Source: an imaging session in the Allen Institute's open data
# Sustain or collapse: two ways the visual cortex answers the same picture

In this mouse, the primary visual cortex had two different responses to the same picture. Both began with a volley of activity about a tenth of a second after the picture appeared. Then the cells either kept firing or fell almost silent together, at every depth imaged, with the picture still on the screen. When the mouse sat still, a little over half of the flashes ended in this collapse. The average response therefore describes something the circuit seldom did.

The collapse appears to belong to a rhythm of pauses and rebounds, at about four cycles a second, that the flashes set off and pace. A change of picture usually overrides it for one flash. Much of the extra activity that a new picture evoked in the deeper cells came from this shift in the odds between two states.

## The circuit and the experiment

Primary visual cortex receives the eyes' signals through the thalamus. Its cells excite one another, recruit local inhibition and send signals back to the thalamus, so a picture enters a loop with dynamics of its own.

The animal was a female of about six and a half months, whose neurons, excitatory and inhibitory alike, were targeted with the calcium sensor jGCaMP8s. The sensor was tethered to ribosomes to concentrate it in cell bodies. The recording follows 3,318 cells in a column 400 µm wide, at eight nominal depths from 53 to 304 µm, each imaged about 11 times a second. Finer timings come from averaging over many flashes, and absolute times are uncertain by about 20 ms. "Deep cells" here means the 1,248 in the lowest three planes.

The mouse was at the training stage that introduces natural pictures to a change-detection task. One of eight pictures flashed for 250 ms, followed by 500 ms of grey, and repeated until another replaced it. Licking at the change earned water. The hour held 4,802 flashes and 306 changes, 14 of them with free water, and had five minutes of grey screen on either side and a film at the end. In the first 24 minutes the mouse caught 66% of changes and licked at 3 of 15 sham changes. Afterwards it largely gave up, catching 16% and licking at none of 28 shams. It was still, neither moving the wheel nor licking, for half of the flashes, and four fifths of these came in the later, disengaged period.

The picture code was sparse, as expected for this area. Although 74% of cells distinguished the pictures to some degree, each picture strongly drove only 2–4% of them, and four in five strongly driven cells had a single such picture. Large calcium events, meaning abrupt jumps of over four times the noise and probably bursts of spikes, came about once a minute in the median cell. The busiest tenth of the cells produced 39% of them.

## 1. The column stays active or shuts down as a whole

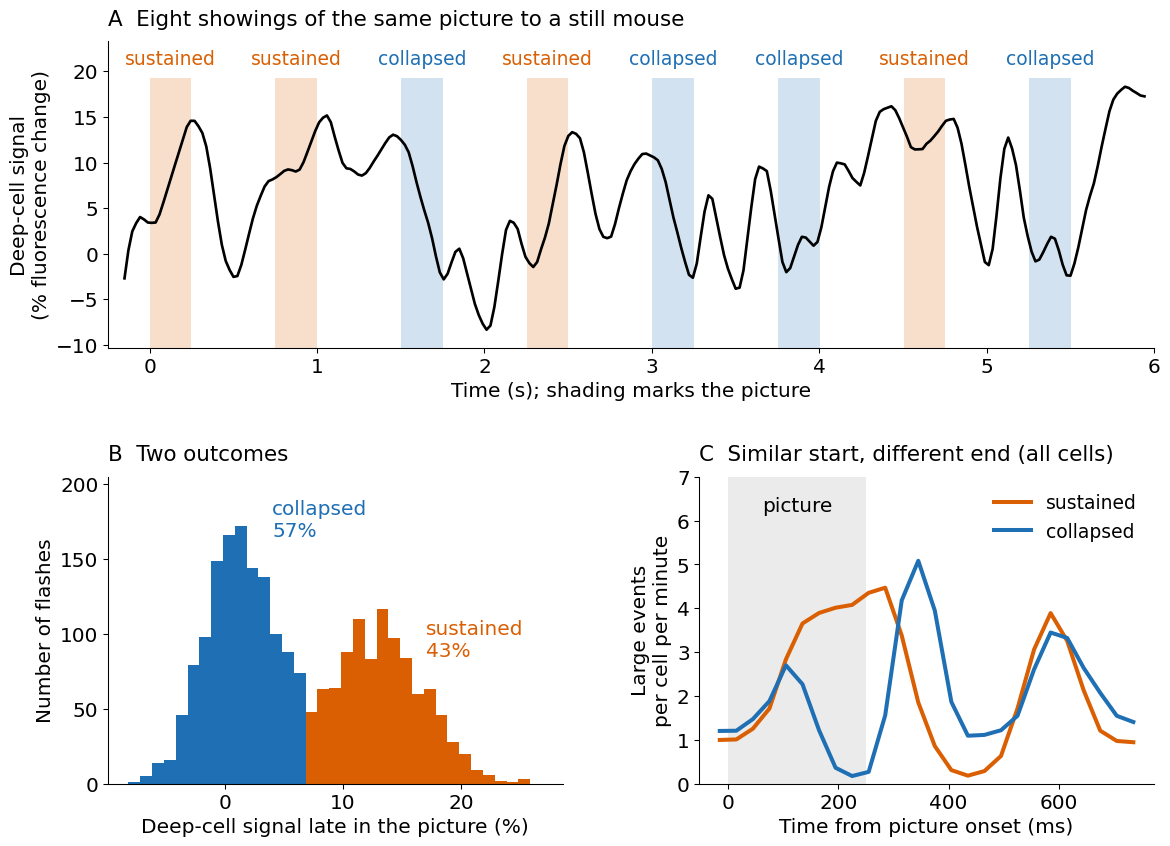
Late in a flash, 180–250 ms after onset, the deep cells' mean fluorescence clustered around two levels, 1% and 13% above baseline (panels A and B). Of 2,284 repeated flashes shown to the still mouse, 57% collapsed to the lower level. Seven of the eight pictures produced two levels on their own, so the split does not come from mixing strong and weak pictures.

The two outcomes started nearly alike (panel C). The first volley contained an average of 11.7 large events across the column on sustained flashes and 10.5 on collapsed ones. About 140 ms later the counts were 21.6 and 1.6, a thirteenfold difference. During a collapse the event rate was about a fifth of that on a blank screen. The picture had pushed the cortex below its resting activity.

Almost no cell escaped. With the outcome judged from other planes, 90% of cells were reliably dimmer in a collapse, including 97% of the deep ones. Only a handful were brighter. The two levels were most distinct in the deep planes, but large events fell by about 90% or more at every depth.

Movement of the tissue or stray background light explains this poorly. Movement should brighten some cells as it dims others, and 56–88% of cells in each plane tested kept the effect after the surrounding signal was subtracted in full. A blink is also unlikely, because the first volley arrived nearly intact and the picture's removal still evoked a strong response.

A likely mechanism is a loss of shared excitation, whether from the thalamus or from the cortex itself. Cells that keep one another firing can stop together once their drive falls below a critical level. If cortical inhibitory cells were holding the column down by firing harder throughout the pause, a sizeable group should have brightened, and no such group appeared. Calcium imaging reports fast-spiking inhibitory cells poorly, however, and could easily miss a brief inhibitory volley that starts the collapse.

## 2. Pauses keep time with the picture's onset and offset

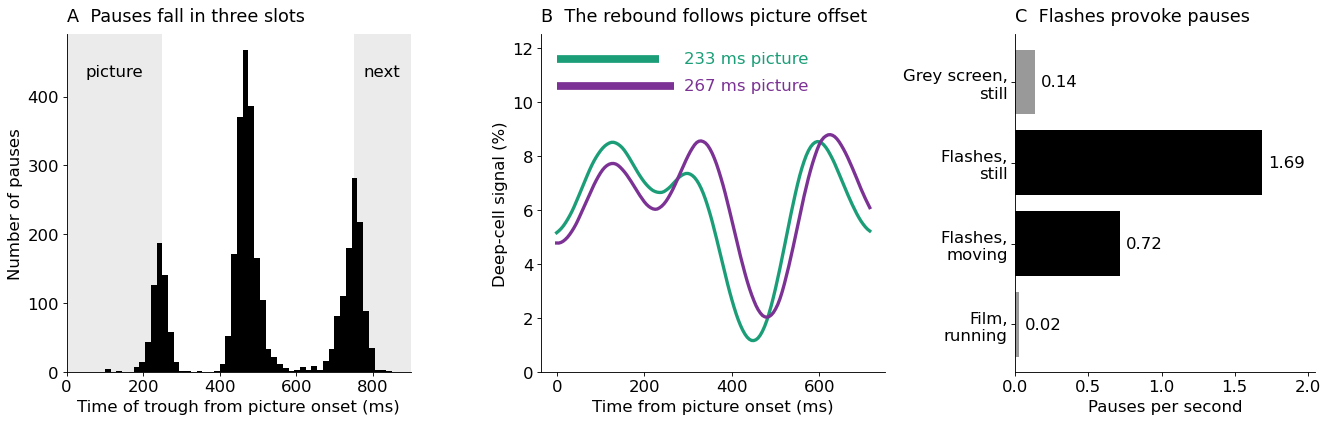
The collapse was one of three recurring pauses, seen as sharp dips in the deep cells' signal with a median width of 160 ms. Their troughs fell about 245, 470 and 750 ms after picture onset (panel A). Of 3,482 pauses, 89% lay within 40 ms of one of these times, where even spacing would give about a third. The first followed the picture's arrival, the second followed its removal, and the third followed a rebound of activity in the grey interval. The first often merged with the second, which makes its peak in the figure too small.

The rebound comes shortly before the next picture and could be mistaken for anticipation. An irregularity of the display tests this, because some pictures lasted 233 ms and others 267 ms. After the longer ones the rebound came 29 ms later (95% interval 24–33 ms), nearly the whole difference, while the onset response did not move (panel B). The picture's disappearance sets the clock.

The rhythm may also run briefly unaided. After the last flash of the session, the deep cells paused in the usual slots at 0.48 and 0.76 s, once more at 1.04 s, and then not again for ten seconds. That single observation gives a period of 280 ms, the same as the gap between the second and third pauses during the task.

Stillness alone did not produce much of this. In the still mouse, the column paused 1.7 times a second during flashes and 0.14 times a second on a grey screen (panel C).

Other work has described visually evoked 3–5 Hz oscillations that reduce the responses of mouse visual cortex (Einstein and colleagues, 2017), and has tied such rhythms to the loop with the thalamus (Nestvogel and McCormick, 2022). Recordings from inside single cells show that a similar rhythm grows with stimulus familiarity, and a cortical network model can reproduce it (Journal of Neuroscience, 2021, 41:2656). The pauses here are probably the quiet phases of that family of rhythms. The task's timing may favour them, since 250 ms on and 500 ms off are close to one and two such cycles. The same coincidence makes the circuit's own pace hard to separate from that of the screen.

## 3. The grey interval holds a faint echo of the picture

The rebound was no minor feature. In the still mouse, the last 230 ms of grey, just under a third of each cycle, held 33% of all large events, about as many as the 35% during the response to the picture itself. That was 1.8 times the rate on a steady blank screen. The rebound began in the middle and deep planes, reaching half height at 532–540 ms, and arrived in the most superficial plane at 559 ms.

It also carried some of the picture. A group of 332 cells with a clear favourite at picture onset produced 2.4 times as many events in the rebound after that picture as after the others, on separate trials. These were fresh jumps in calcium after the pause, so they are more than the fading tail of the first response.

The echo was weak, however, and a tenth of those cells supplied over half of it. The picture-specific pattern across cells correlated at 0.16 between onset and rebound, against 0.68 between two sets of onsets. The rebound leaned on cells that were busy anyway. Of the tenth with most rebound events, 46% were also in the top tenth on a blank screen, against 29% for the response to the picture, although some overlap arises because events are easier to detect in some cells. A plausible reading is that the network restarts through its most excitable cells, with a slight bias towards those that have just been driven.

## 4. One thin sheet of cells answers first

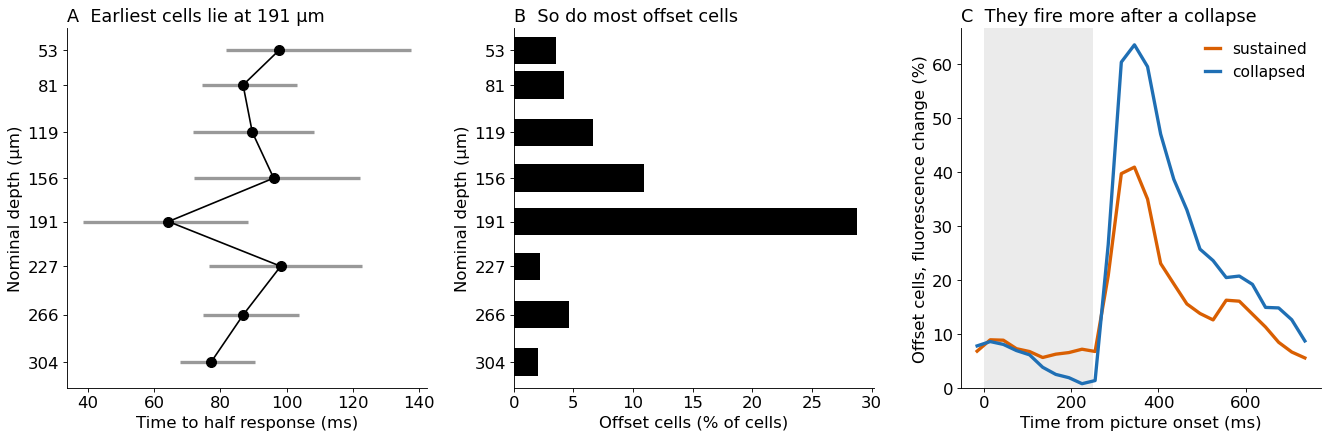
Response timing changed abruptly with depth (panel A, medians and middle halves of 782 clearly driven cells). Cells at 191 µm reached half of their response to a new picture in 64 ms. Cells just 35 µm above took 96 ms, and those 36 µm below took 98 ms. Responses quickened again towards the deepest plane, at 77 ms. The plane above was scanned at the same instant as the fast one, so scanning order cannot explain the lead.

The fast plane was also rich in offset cells, which fire when a particular picture disappears (panel B). They made up 29% of cells at 191 µm, 11% in the plane above and 2% in the plane below. In the fast plane, onset and offset each evoked a repeatable picture-specific pattern, with correlations of 0.71 and 0.76 between separate trials. Yet the two patterns did not resemble each other, correlating at about −0.1. A picture and its removal recruit different cells, as expected if each cell prefers a particular arrangement of light and dark, whose change reverses at offset.

Thalamic axons are known to end mainly in layer 4, with a second zone deeper down. A fast sheet, a slow sheet beneath it and another fast zone resemble layer 4, upper layer 5 and deeper layer 5. Cell bodies were also larger in the two lowest planes, about 12.4 µm across against 10.6 µm in the middle ones. But 191 µm is much too shallow for layer 4 in a typical mouse. Either the nominal depths understate the true ones, this cortex was thin or compressed, or the sheet is a specialised part of layer 3. The timing is measured, while the layer names are a guess.

## 5. The picture's removal evokes more after a collapse

The 216 offset cells at 156 and 191 µm responded more strongly when the column had just collapsed (panel C above). For the same picture, their fluorescence reached 52% above baseline after a collapse and 32% after sustained activity. Three quarters of them showed this preference, and roughly half more than doubled their response. The difference held within single runs of one picture, so slow changes in the animal's state do not explain it.

Large events at offset were more than twice as frequent across these two planes, and 1.6 to 2.4 times as frequent in five of the other six. The exception was the slow plane at 227 µm, which had almost no offset burst after either outcome.

On collapsed flashes, activity thus shifts from the late part of the picture to the moment of its removal. Thalamic relay cells are known to fire bursts after being inhibited, so a thalamus that had paused along with the cortex could deliver just such an enlarged offset volley. Recovery of synapses during the silence, or relief from local inhibition, would also fit.

## 6. A new picture tips the odds for a single flash

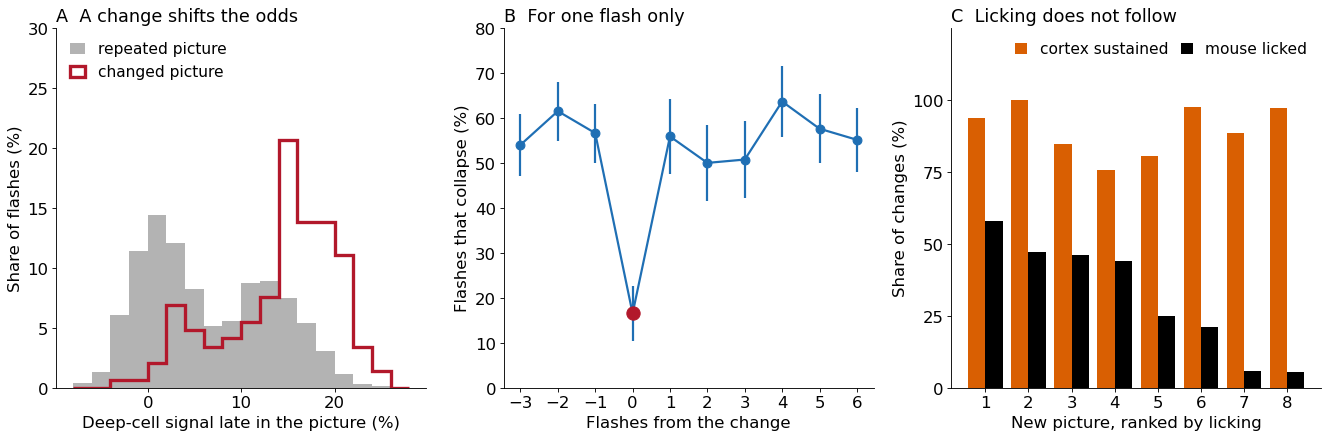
In the still mouse, only 24 of 145 changed pictures collapsed, or 17%, against 57% of repeats (panel A). None of these changes drew a lick during the flash, so the difference does not depend on responding. On the very next showing of the new picture, the collapse rate was back at 56%, and it stayed near that level (panel B, with 95% intervals).

The shift in odds accounted for 63% of the extra late activity that changes evoked in deep cells. The remainder came from higher activity within each outcome. Cells tuned to the picture adapted just as abruptly. Their large events fell by 43% at the first repeat and had fallen only a little further, by 48%, at the fourth.

The simplest mechanism is that a new picture reaches unadapted cells and synapses and gives the network a harder push. The first volley was indeed 1.9 times as large on changes. But its size does not tell the whole story. Among flashes with a volley 1.5 to 2 times the usual size, 52% of 234 repeats collapsed, against 17% of 36 changes. What matters may be which cells fire, or how long their input lasts.

The odds varied with other things too. Depending on the picture, 36% to 79% of repeats collapsed. During wheel movement the rate was only 23%, and in the still mouse it rose from 45% in the first third of the hour to 60% in the last. Both effects fit arousal stabilising the active state, although pupil size was not available to confirm it.

The network's own recent history mattered less. Collapse was somewhat likelier when the picture met an active column than a pausing one, 63% against 52%. The outcome of the previous flash had no detectable effect once picture and time in the session were allowed for. The circuit appears to remember which picture it last saw much better than how it answered.

## 7. The cortex registered changes that the mouse ignored

It is tempting to suppose that the mouse missed a change when its cortex collapsed. The data mostly say otherwise. Activity was sustained on 95% of the 92 detected changes, but also on 87% of the 200 missed ones. A collapse may have hurt, since the mouse caught 5 of 31 such changes, or 16%, against 33% of the rest (p = 0.06), but collapses were too rare to explain most misses. All 31 misses in the first 24 minutes had sustained responses. Pauses in the three seconds before a change did not predict the outcome once picture, time and prior movement were allowed for. Hits did have slightly larger population responses, but the link was weak, with a correlation of 0.14 after the same allowances.

Time in the session mattered much more, with 169 of the 200 misses coming after the first 24 minutes. So did the identity of the incoming picture (panel C above). The mouse caught 58% of changes to one picture and only 4 of 71 changes to the two it neglected most. The outgoing picture made no difference, with hit rates of 28–33% for all eight. Yet the two neglected pictures sustained the cortex on 93% of changes, against 88% for the rest. On every change, hit or miss, a single snapshot of the column about 220 ms after onset was enough to identify the new picture.

This column therefore carried both the picture's identity and a strong signal of change, and the mouse often failed to use them. The limit probably lay downstream, in motivation and in what had been learned. One guess is that, at this stage, the animal had learned to lick at the arrival of certain pictures and had not yet generalised to any change. It might also have relied on a part of the screen that this column does not see.

## What remains open

This is one column in one mouse on one day, and calcium signals cannot show that a quiet cell fired no spikes at all. Within those limits, the circuit behaved like a switch whose odds were set by the picture, its recent repetition and the animal's state. Whether familiarity built that tendency cannot be judged from one session. Recording the thalamus at the same time would show whether the collapse begins there or in the cortex.

